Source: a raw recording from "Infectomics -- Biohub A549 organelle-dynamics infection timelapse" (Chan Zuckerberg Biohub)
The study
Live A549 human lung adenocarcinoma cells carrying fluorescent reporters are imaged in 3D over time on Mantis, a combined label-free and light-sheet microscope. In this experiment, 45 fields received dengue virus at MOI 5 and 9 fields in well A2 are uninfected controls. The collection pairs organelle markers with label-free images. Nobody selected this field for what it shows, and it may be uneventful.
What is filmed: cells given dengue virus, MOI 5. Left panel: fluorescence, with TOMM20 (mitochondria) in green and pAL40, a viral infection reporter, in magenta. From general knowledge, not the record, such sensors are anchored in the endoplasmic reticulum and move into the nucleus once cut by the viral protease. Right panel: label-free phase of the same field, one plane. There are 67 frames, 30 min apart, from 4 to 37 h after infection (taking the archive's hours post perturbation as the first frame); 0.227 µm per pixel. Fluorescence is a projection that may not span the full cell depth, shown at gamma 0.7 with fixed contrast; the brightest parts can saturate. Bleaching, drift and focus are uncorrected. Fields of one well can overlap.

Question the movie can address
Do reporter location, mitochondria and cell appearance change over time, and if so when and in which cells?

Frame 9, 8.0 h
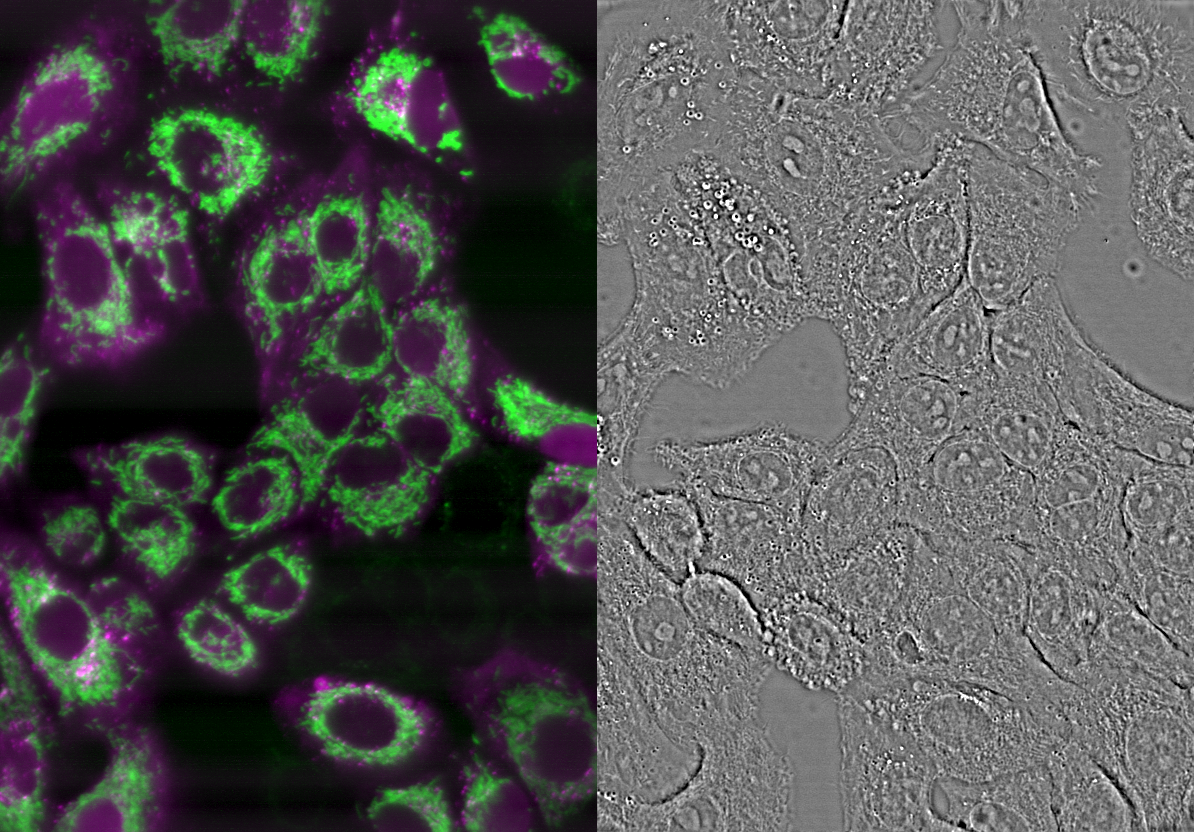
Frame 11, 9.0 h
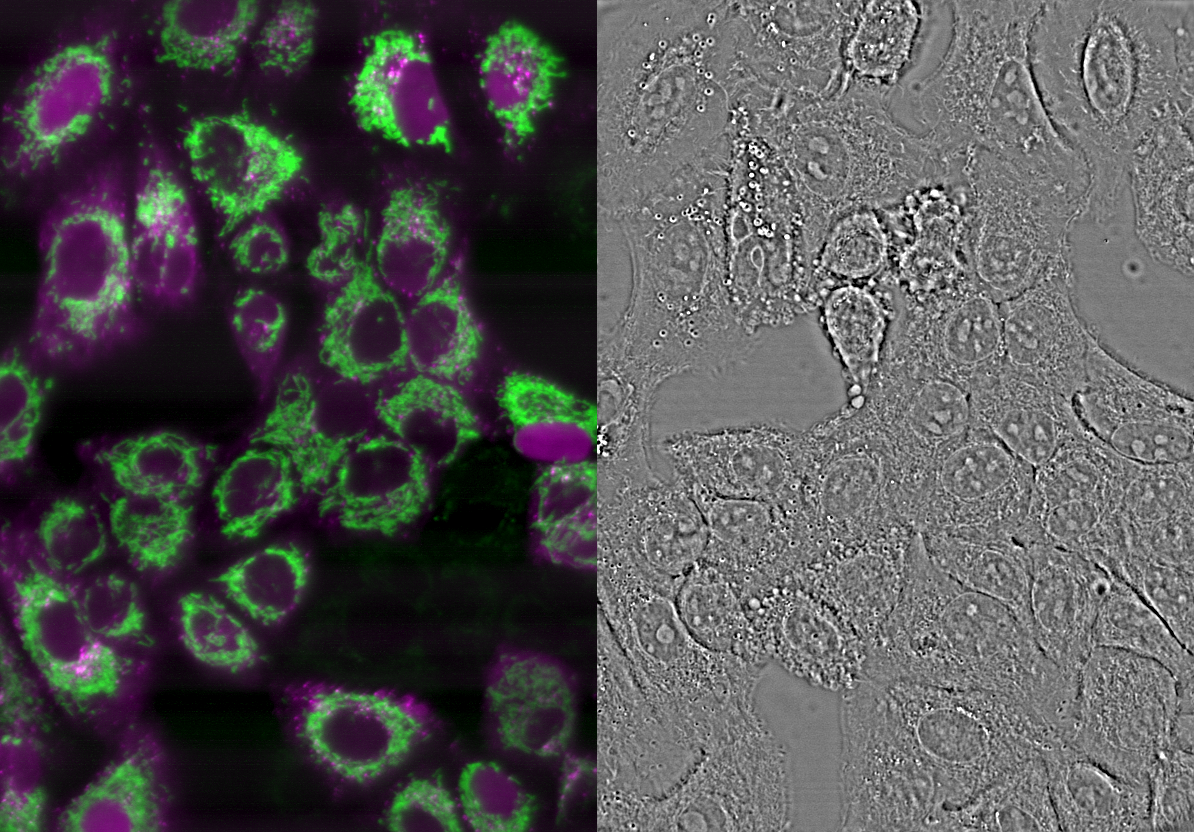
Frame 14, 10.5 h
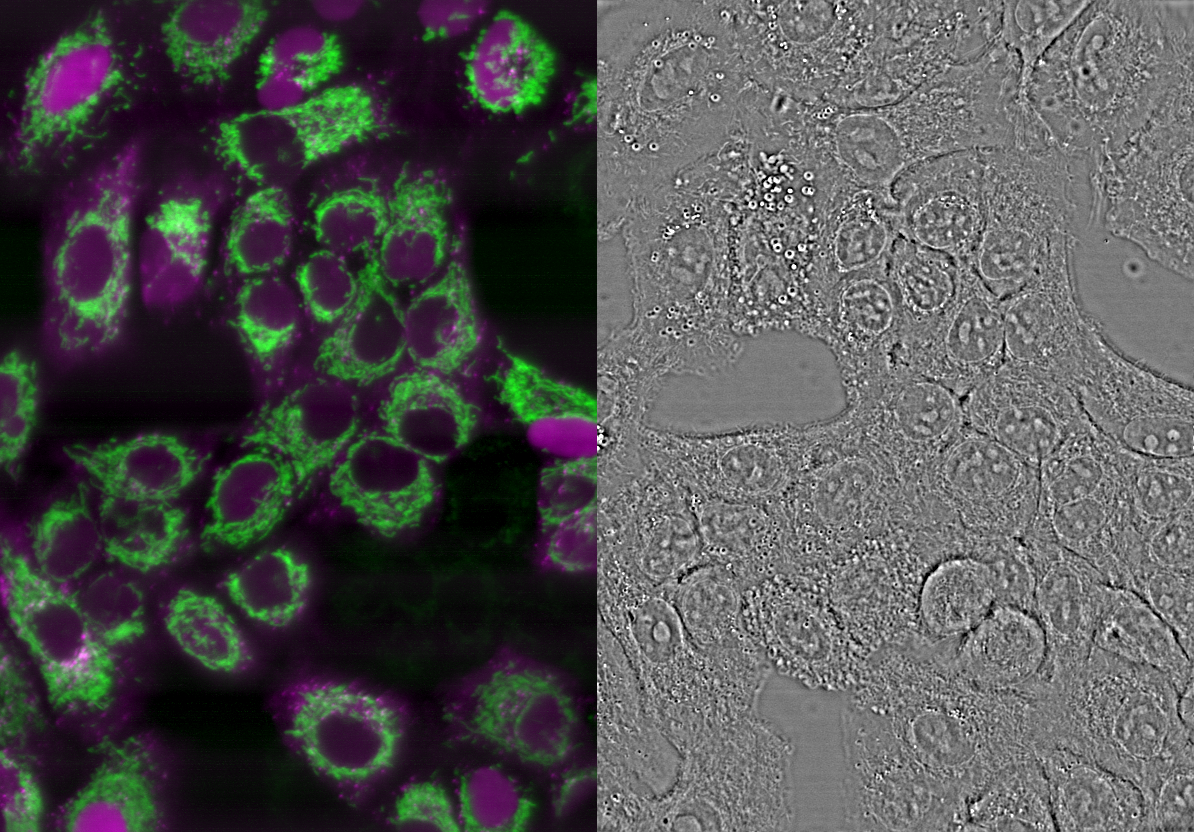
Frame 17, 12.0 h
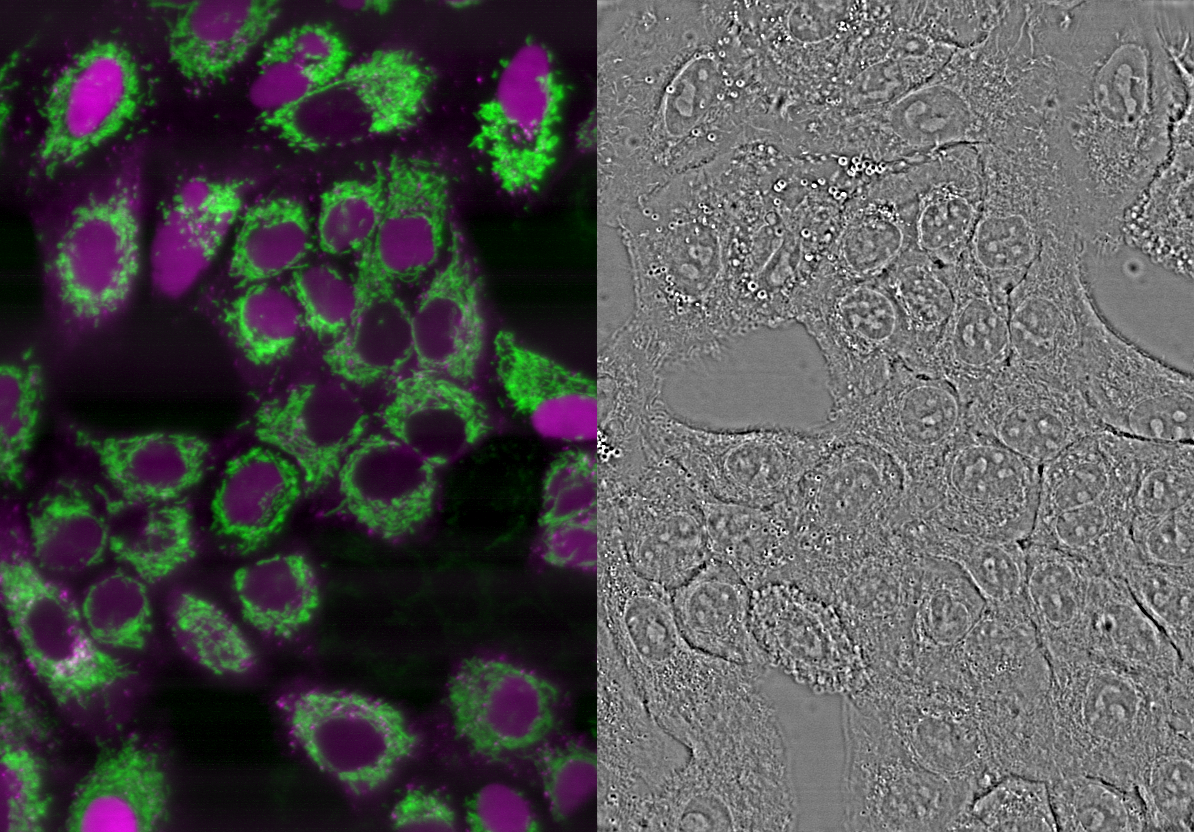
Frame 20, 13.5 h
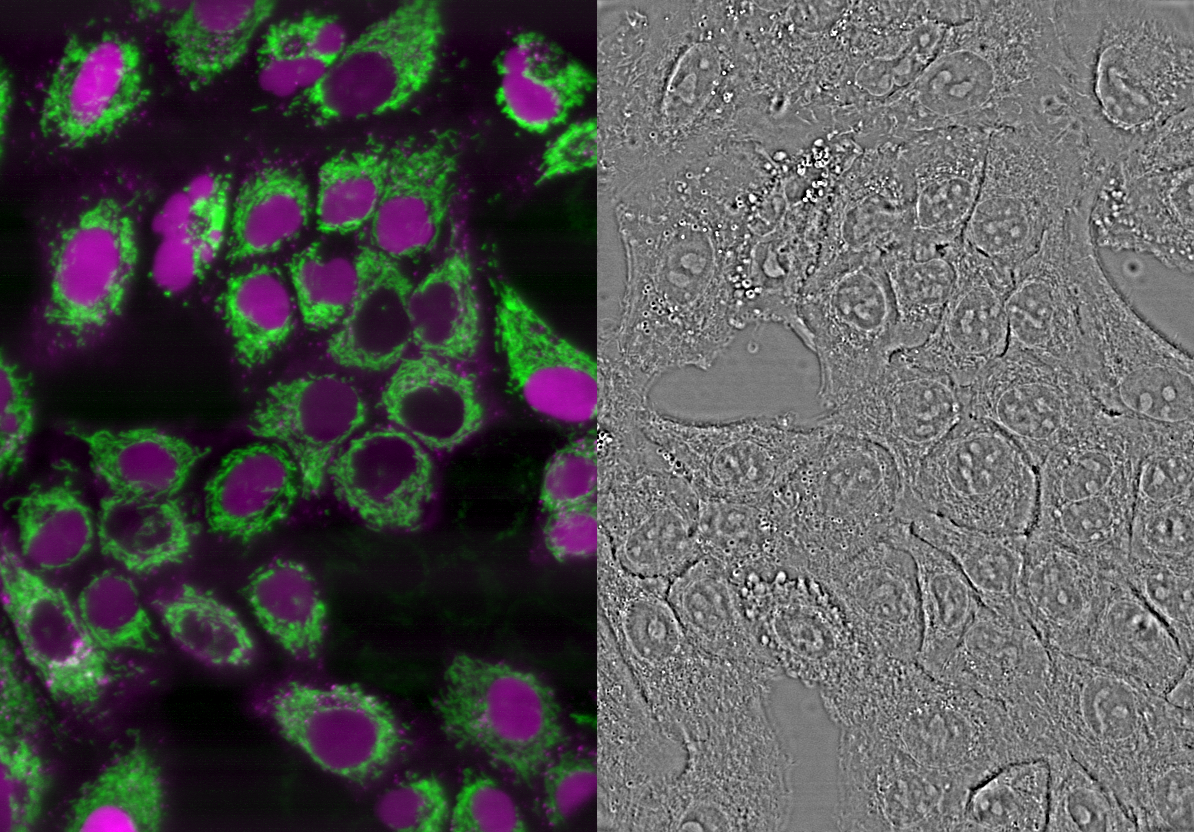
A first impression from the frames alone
The first cell seen to fill with reporter is among the last to die. Frames: this nucleus gains reporter from about 8 to 9 h, stays among the brightest, and the cell collapses only at about 36.5 h, roughly 27 h later. The upper-right cell is clearly positive by about 12 h and collapses at 26 h, and the large cell left of the gap brightens at about 13 to 14 h and collapses by 30 h. Inference: time since reporter entry does not set time of death, so death is probably gated by something other than accumulated protease activity, such as innate signalling, cell size or ER reserve. The notes showed that brightness does not predict order; this adds that onset does not either, at least for this cell.

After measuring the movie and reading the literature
Early dengue reporter signal, late or no death
One dengue-exposed cell whose nucleus filled with the reporter early died about 27 hours later, and across five movies 24 of 55 early-filling cells were still alive at the end against 11 seen to die, so there is no fixed countdown from signal to death, although an effect of timing on risk is not ruled out.

In this field, A549 cells given dengue virus move a reporter into the nucleus from about 7-8 h, and some later bleb and collapse. The first reader proposed that the first cell to fill was among the last to die, so onset does not set time of death.

What could not be tested comes first. Five of 45 infected fields were tracked, with 16 well-followed deaths; no caspase or interferon signal exists. With survivors included, later filling tended towards lower risk (hazard ratio 0.43 per 5 h, 0.16-1.18, p=0.054). Onset may therefore matter.

The core event is real. The upper-left nucleus reaches half its peak at 9.5 h and collapses at 36.5 h. The bright cell collapses, not its dim neighbour. The cell left of the gap fills at about 12-13 h and is lost at 30 h.

The framing is weaker. A right-edge cell looks filled at f8, before this one, and leads by half-maximum, though the automatic onset puts the upper-left cell first (f9 against f11). The upper-right comparison joins two cells: the one positive by 12 h leaves the corner intact, and the one collapsing at 26 h entered already positive.

The right-edge early filler divided at about 22 h, and both daughters regained reporter and lived to 37 h. Mitosis-like rounding of reporter-positive cells appears in three other infected movies (five cells), with daughters not followed.

Among 88 tracks whose filling was seen, 16 died, 49 were alive at the end and 23 were lost. Delay to death had a median of 19.5 h and ranged from 13.5 to 28.5 h; onset did not correlate with death time among the dead (rho -0.11, p=0.69). Of 55 tracks filled by 11.5 h, 11 died and 24 survived; of 42 filled at 12-20.5 h, 9 died and 23 survived. The control gave one false track.

This rules against a fixed clock in these fields. It does not show that onset is irrelevant, and the cause of death is untested.

Could processing produce it? Collapse and survival are seen in fluorescence and label-free phase, so projection is unlikely. Onset is exposed: a projection that misses part of the nucleus, gamma, edge cropping and starting brightness can shift it by a few frames, but not by the 15 h range of delays. Filming to 37 h truncates long delays.

The record reports none of this. The nearest paper opened, FlavER, gives onset near 8 h and per-cell half-times over 20 h, without death in the passages read. What remains is a modest new case of known single-cell variability.

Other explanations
1. Onset sets a fixed death clock: against it, delay SD 4.3 h and survivors more than 20 h after fill; about 5%.
2. Earlier fill modestly raises hazard on top of large variability: HR 0.43, p=0.054; about 50%, compatible with the best explanation.
3. Early rank of cell 82 reflects high reporter expression or detection: it starts brighter; about 40%. Reporter entry is not accumulated protease dose, so 'not gated by accumulated protease' does not follow.
4. The collapsing cell is the dim neighbour: excluded.
5. Deaths driven by phototoxicity or secreted factors: the uninfected cells looked healthy in the eight frames viewed, but control deaths were not counted and bystander signals are not testable; about 15%.
6. Track errors, missed deaths or relinked tracks inflate the scatter: the delay minimum of 5 h in the non-edge set probably includes late-started fragments; about 15% for the strict set.

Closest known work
Nearest: PMC9640912 (opened in passages): FlavER, an ER-anchored dengue protease reporter in U2OS cells. Same: nuclear translocation from about 8 h, half-maximum time fitted per cell (n=23). Differs: 20 h movies; the passages read give no onset-to-death link. Left as new: the spread of delays and the survivors to 37 h in A549.
PMC8100109 (opened in passages): single-cell GFP-poliovirus, distributions of reporter midpoint and lysis time, with their relations in Fig. S1 (not seen), and cells fitted without lysis. Different virus; the passages read do not give the midpoint-lysis correlation.
PMC8402812 (search abstract, not opened): review of infection variability.
PMC11166935 (search abstract, not opened): label-free SARS-CoV-2 organelle dynamics up to death.
PMC5180086 (search abstract, not opened): Zika causes mitosis abnormalities and apoptosis in neural progenitors.

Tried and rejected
A first nuclear detector gave 46 false tracks in the uninfected control; a mitochondria-exclusion test cut this to 1. A multiprocessing run returned nothing. Phase-texture death calls included false positives (mitosis, neighbouring debris, one duplicated cell), removed by eye; in the main movie they flagged 13 of the 14 deaths listed by eye (missing track 88), so some deaths elsewhere may be missed and counted as lost. Death-only correlations differ in sign: main movie rho -0.34, p=0.34 (half-maximum -0.51, p=0.13; n=10); others +0.64, p=0.17 (n=6). Lobes of one multinucleate cell were excluded; daughters 178 and 180 were given their mothers' onset, so 178 and its sister 46 are not independent.

